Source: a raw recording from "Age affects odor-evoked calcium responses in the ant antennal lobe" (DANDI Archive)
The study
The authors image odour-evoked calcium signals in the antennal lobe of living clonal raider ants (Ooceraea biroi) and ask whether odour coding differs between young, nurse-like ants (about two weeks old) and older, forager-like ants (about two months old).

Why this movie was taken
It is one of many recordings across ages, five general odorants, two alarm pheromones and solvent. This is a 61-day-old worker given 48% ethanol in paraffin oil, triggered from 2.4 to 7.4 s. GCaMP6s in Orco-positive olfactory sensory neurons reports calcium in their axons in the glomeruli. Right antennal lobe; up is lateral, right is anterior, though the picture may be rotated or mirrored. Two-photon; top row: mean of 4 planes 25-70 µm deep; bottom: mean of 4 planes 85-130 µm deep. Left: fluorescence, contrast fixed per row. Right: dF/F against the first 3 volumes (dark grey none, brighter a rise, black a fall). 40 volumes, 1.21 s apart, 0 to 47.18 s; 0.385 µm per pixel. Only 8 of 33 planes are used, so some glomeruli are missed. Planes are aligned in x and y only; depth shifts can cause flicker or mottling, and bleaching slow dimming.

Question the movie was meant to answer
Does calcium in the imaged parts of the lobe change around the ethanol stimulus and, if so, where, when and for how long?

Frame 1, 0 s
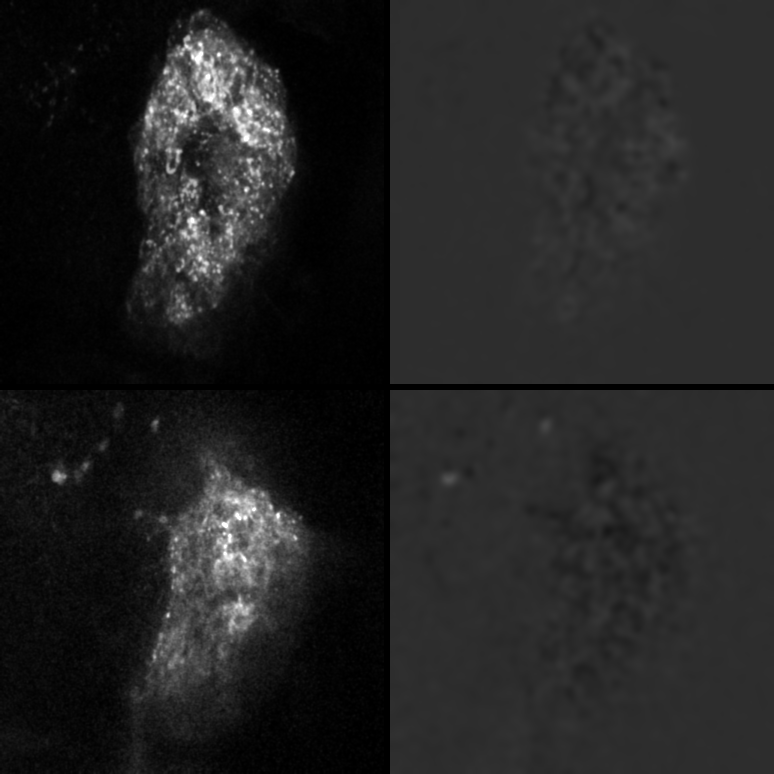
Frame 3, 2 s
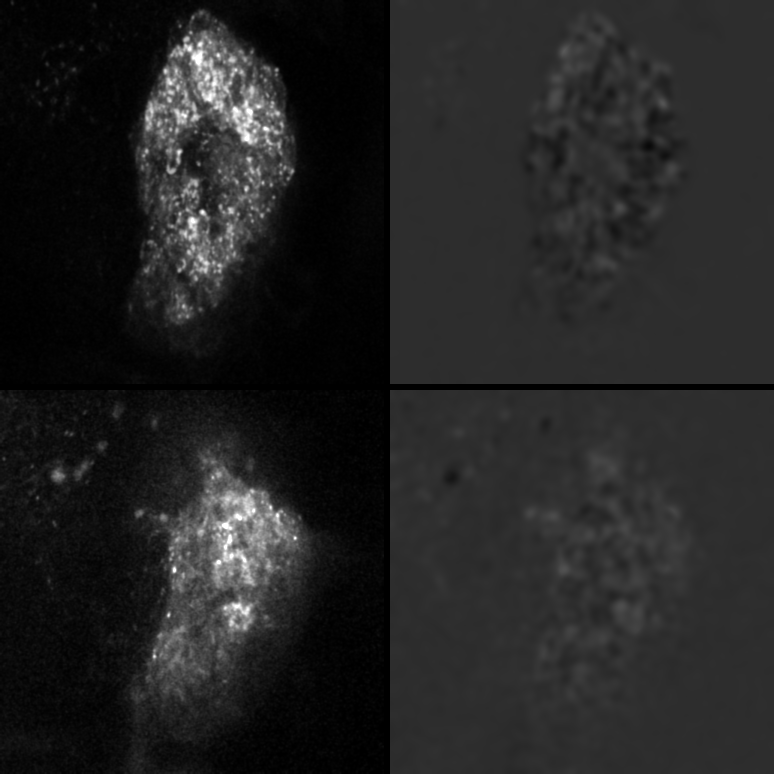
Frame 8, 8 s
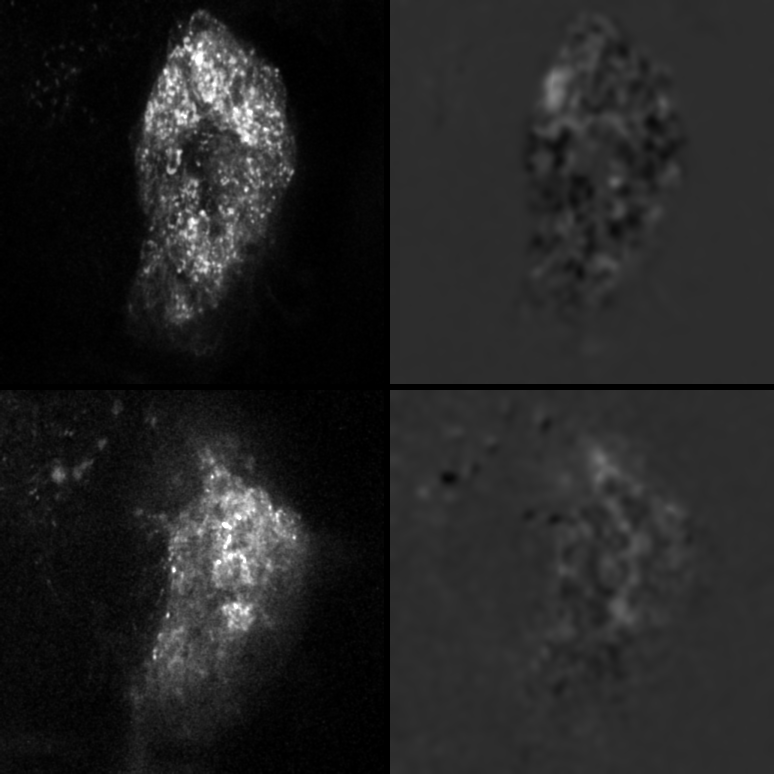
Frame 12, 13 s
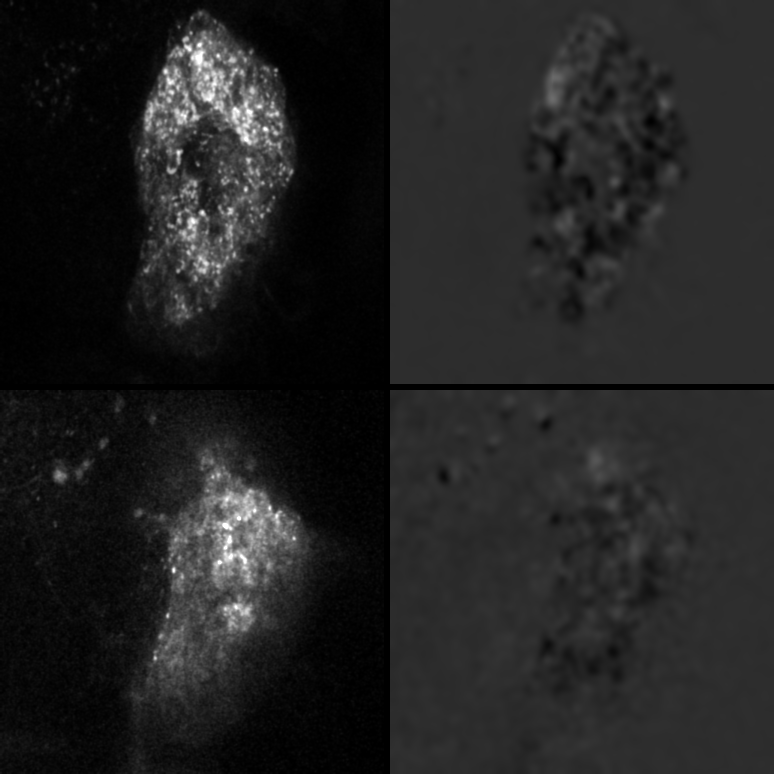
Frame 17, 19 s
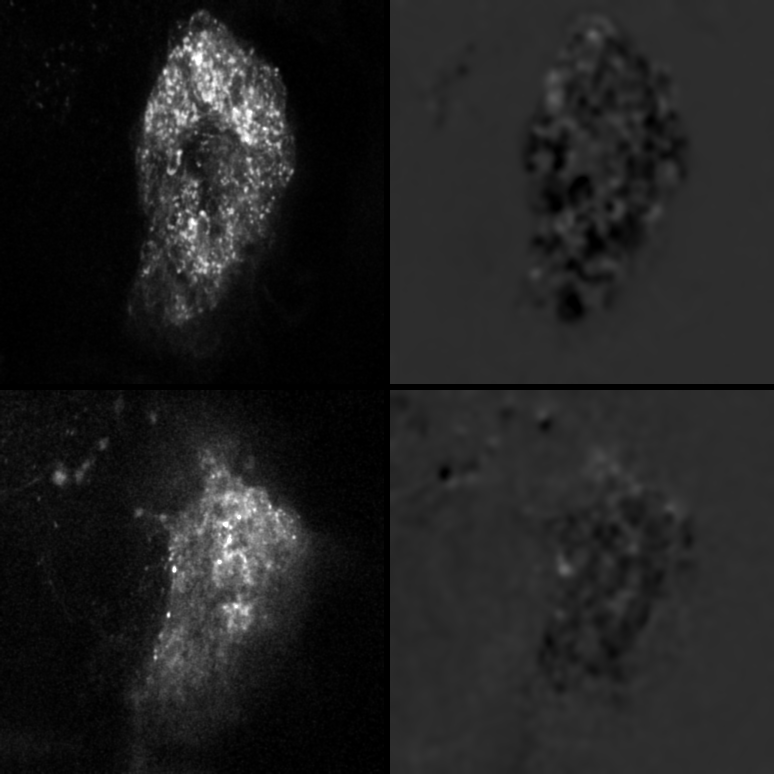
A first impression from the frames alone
Ethanol-timed rise in one small patch that far outlasts the trigger. Seen: one coherent patch stands clear of the mottling by 5 s, is strongest at about 7 to 10 s, is still raised at 15 to 17 s and is nearly gone by 21 to 25 s. Its varicosities and the spaces between them brighten together, and no other shallow area rises as coherently. Known: GCaMP6s usually decays within a few seconds, so the indicator alone is unlikely to set a tail of about 10 s after closure. Inference: lingering vapour, continued sensory firing, slow presynaptic calcium clearance or a local circuit effect on the terminals could sustain it. The notes say a second ethanol trial gave a much weaker rise at the matching place, so adaptation, movement or a changed depth also deserves study.

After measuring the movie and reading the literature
Small smell response fades slowly after ethanol
In one older ant, one small spot of scent-nerve endings brightened around an ethanol puff and faded over roughly ten seconds; it was clear in one of two ethanol trials and at most faint in the other, and it is brief beside the response to another odour in the same ant.

Missing tests come first: no solvent movie was available, depth could not be registered from four-plane averages, and vapour was not measured. What follows rests on one event in one of two ethanol trials of one ant, with at most a faint repeat in the other.

The observation is real as a pixel event. In the shallow slab a patch of 9 by 18 um, about one glomerulus (inference), brightens during the ethanol window, peaks near 32% at 7 to 8.5 s and fades over the next ten seconds or so. It is the lobe maximum, about five standard deviations above same-sized patches. Bright varicosities and dim gaps rise together; sideways drift and clipping are negligible.

Depth movement is the main rival, and averaging four planes could have helped to produce the patch. A ring around it rises a little and the lobe fluctuates in frames 2 to 4. After removing shared fluctuation the patch still reaches 0.23, above 136 of 136 control positions. The tail becomes shorter: half gone 8 s after closure, secure to about 15 s, not above the largest control at 17 to 21 s with two modes, and zero soon after. The puncta pattern changes no more than elsewhere, which is mildly against a depth shift but does not exclude a local tilt. Other slabs contain scan maxima of similar z, so the statistic alone is not proof.

Repetition is weak. In the second ethanol trial the matching place is the scan maximum of 102 positions, but only at 0.06 to 0.08; a full-sized copy added there is recovered at 0.29. Focus, dimming and unknown order prevent calling this adaptation. Ethylpyrazine gives 0.06 there too, so selectivity is unproven. Two other ants given ethanol show no clean counterpart, 0 of 2.

Outlasting the trigger is ordinary here. Ethylpyrazine switches on a deep hot spot at 6 to 7 s that persists to 47 s in 2 of 2 ants (partial clipping). The paper uses about 10 to 16 s as its peak window and reports a slower decline in old ants for 3-hexanone. Slow returns are known in Camponotus and in fly sensory axons, where a 5 s odour recruits calcium stores and repeats adapt.

Best reading: an odour-evoked glomerular response with an ordinary slow tail, about 75%. Its cause (vapour, firing, calcium clearance, indicator) is untested.

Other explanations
1) Depth shift or local tilt, about 15%. For: ring co-rise, lobe mottling, small rises at the same margin in all three movies of this ant, the four-plane mean hides depth. Against: corrected signal four times the control maximum; pixels scale (slope 1.15) with a positive offset and puncta pattern changes no more than elsewhere (correlation 0.923, null median 0.938, 27th percentile). That texture test is neutral to mildly against, not decisive. 2) Mechanical or solvent/airflow response, about 7%: the authors confirmed constant baseline fluorescence under paraffin oil in each ant before continuing; not testable here. 3) Spontaneous activity coinciding with the puff, about 3%. Mechanism, given a true response: residual vapour plus ordinary sensory and indicator decay are sufficient; a special circuit effect is untested. Adaptation in the second trial is possible but confounded by focus (local image correlation 0.77; ethylpyrazine movie 0.87), strong dimming (patch -0.40 by the end) and unknown trial order.

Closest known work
Nearest: PMC11265976 (opened): same dataset and axonal GCaMP6s, late peak window, ethanol-responding glomeruli counted, one age-dependent slow decline (3-hexanone, PGb). Left as new: only the time course of one ethanol-timed patch in one ant. PMC3226658 (opened by passages): Drosophila sensory axon terminals; a 5 s odour recruits a delayed calcium-store component, octanol responses can exceed 60 s, repeats at 5 min adapt; different reporter and species. PMC2841603 (opened by passages): Camponotus fellah antennal lobe, most responses return to baseline over several seconds, some with a prolonged tonic part; projection neurons, 1 s stimuli. PMC5960692 (opened by passages): Drosophila sensory axons, a share of responses classed as prolonged after 10 s odour with near-rectangular measured pulses; most return within 20 s. PMC4994068 (opened by passages): intense odour prolongs peripheral firing, sharpened at terminals by GABA. PMC12758820 (opened by passages): slow signal decay after valve closing is seen mainly for low-volatility odorants and partly made by the detector; ethanol decay not found there. PMC13733831 (abstract only): spontaneous activity in ant pupae.

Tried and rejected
Whole-frame xy drift (0.5 px or less) and patch clipping rejected as causes. Shared fluctuation removed with 1, 2, 3 and 5 modes: response survives, tail shortens, and with 2 modes frames 15-18 are no longer above the largest control. Quartile rise rechecked with late-frame sorting. Puncta-pattern test for depth: no excess change, not decisive. Adaptation not accepted because focus, dimming and order are confounded. Selectivity not accepted because of the similar small value in ethylpyrazine. Full-sized repeat excluded by injection. Scan false-positive check: similar robust z also occurs in other slabs (deep slab of the main movie 5.3 at another spot; one other ethanol ant 6.1 deep and elsewhere), some of these perhaps real, so z alone is not proof. That scan missed the same-ant ethylpyrazine deep hot spot seen in a check (maximum only 0.032; slow onset and mask edge probably explain it), so its negatives are weak there. Indicator-kinetics search gave titles only; GCaMP6s decay is general knowledge. Other searches: checks.

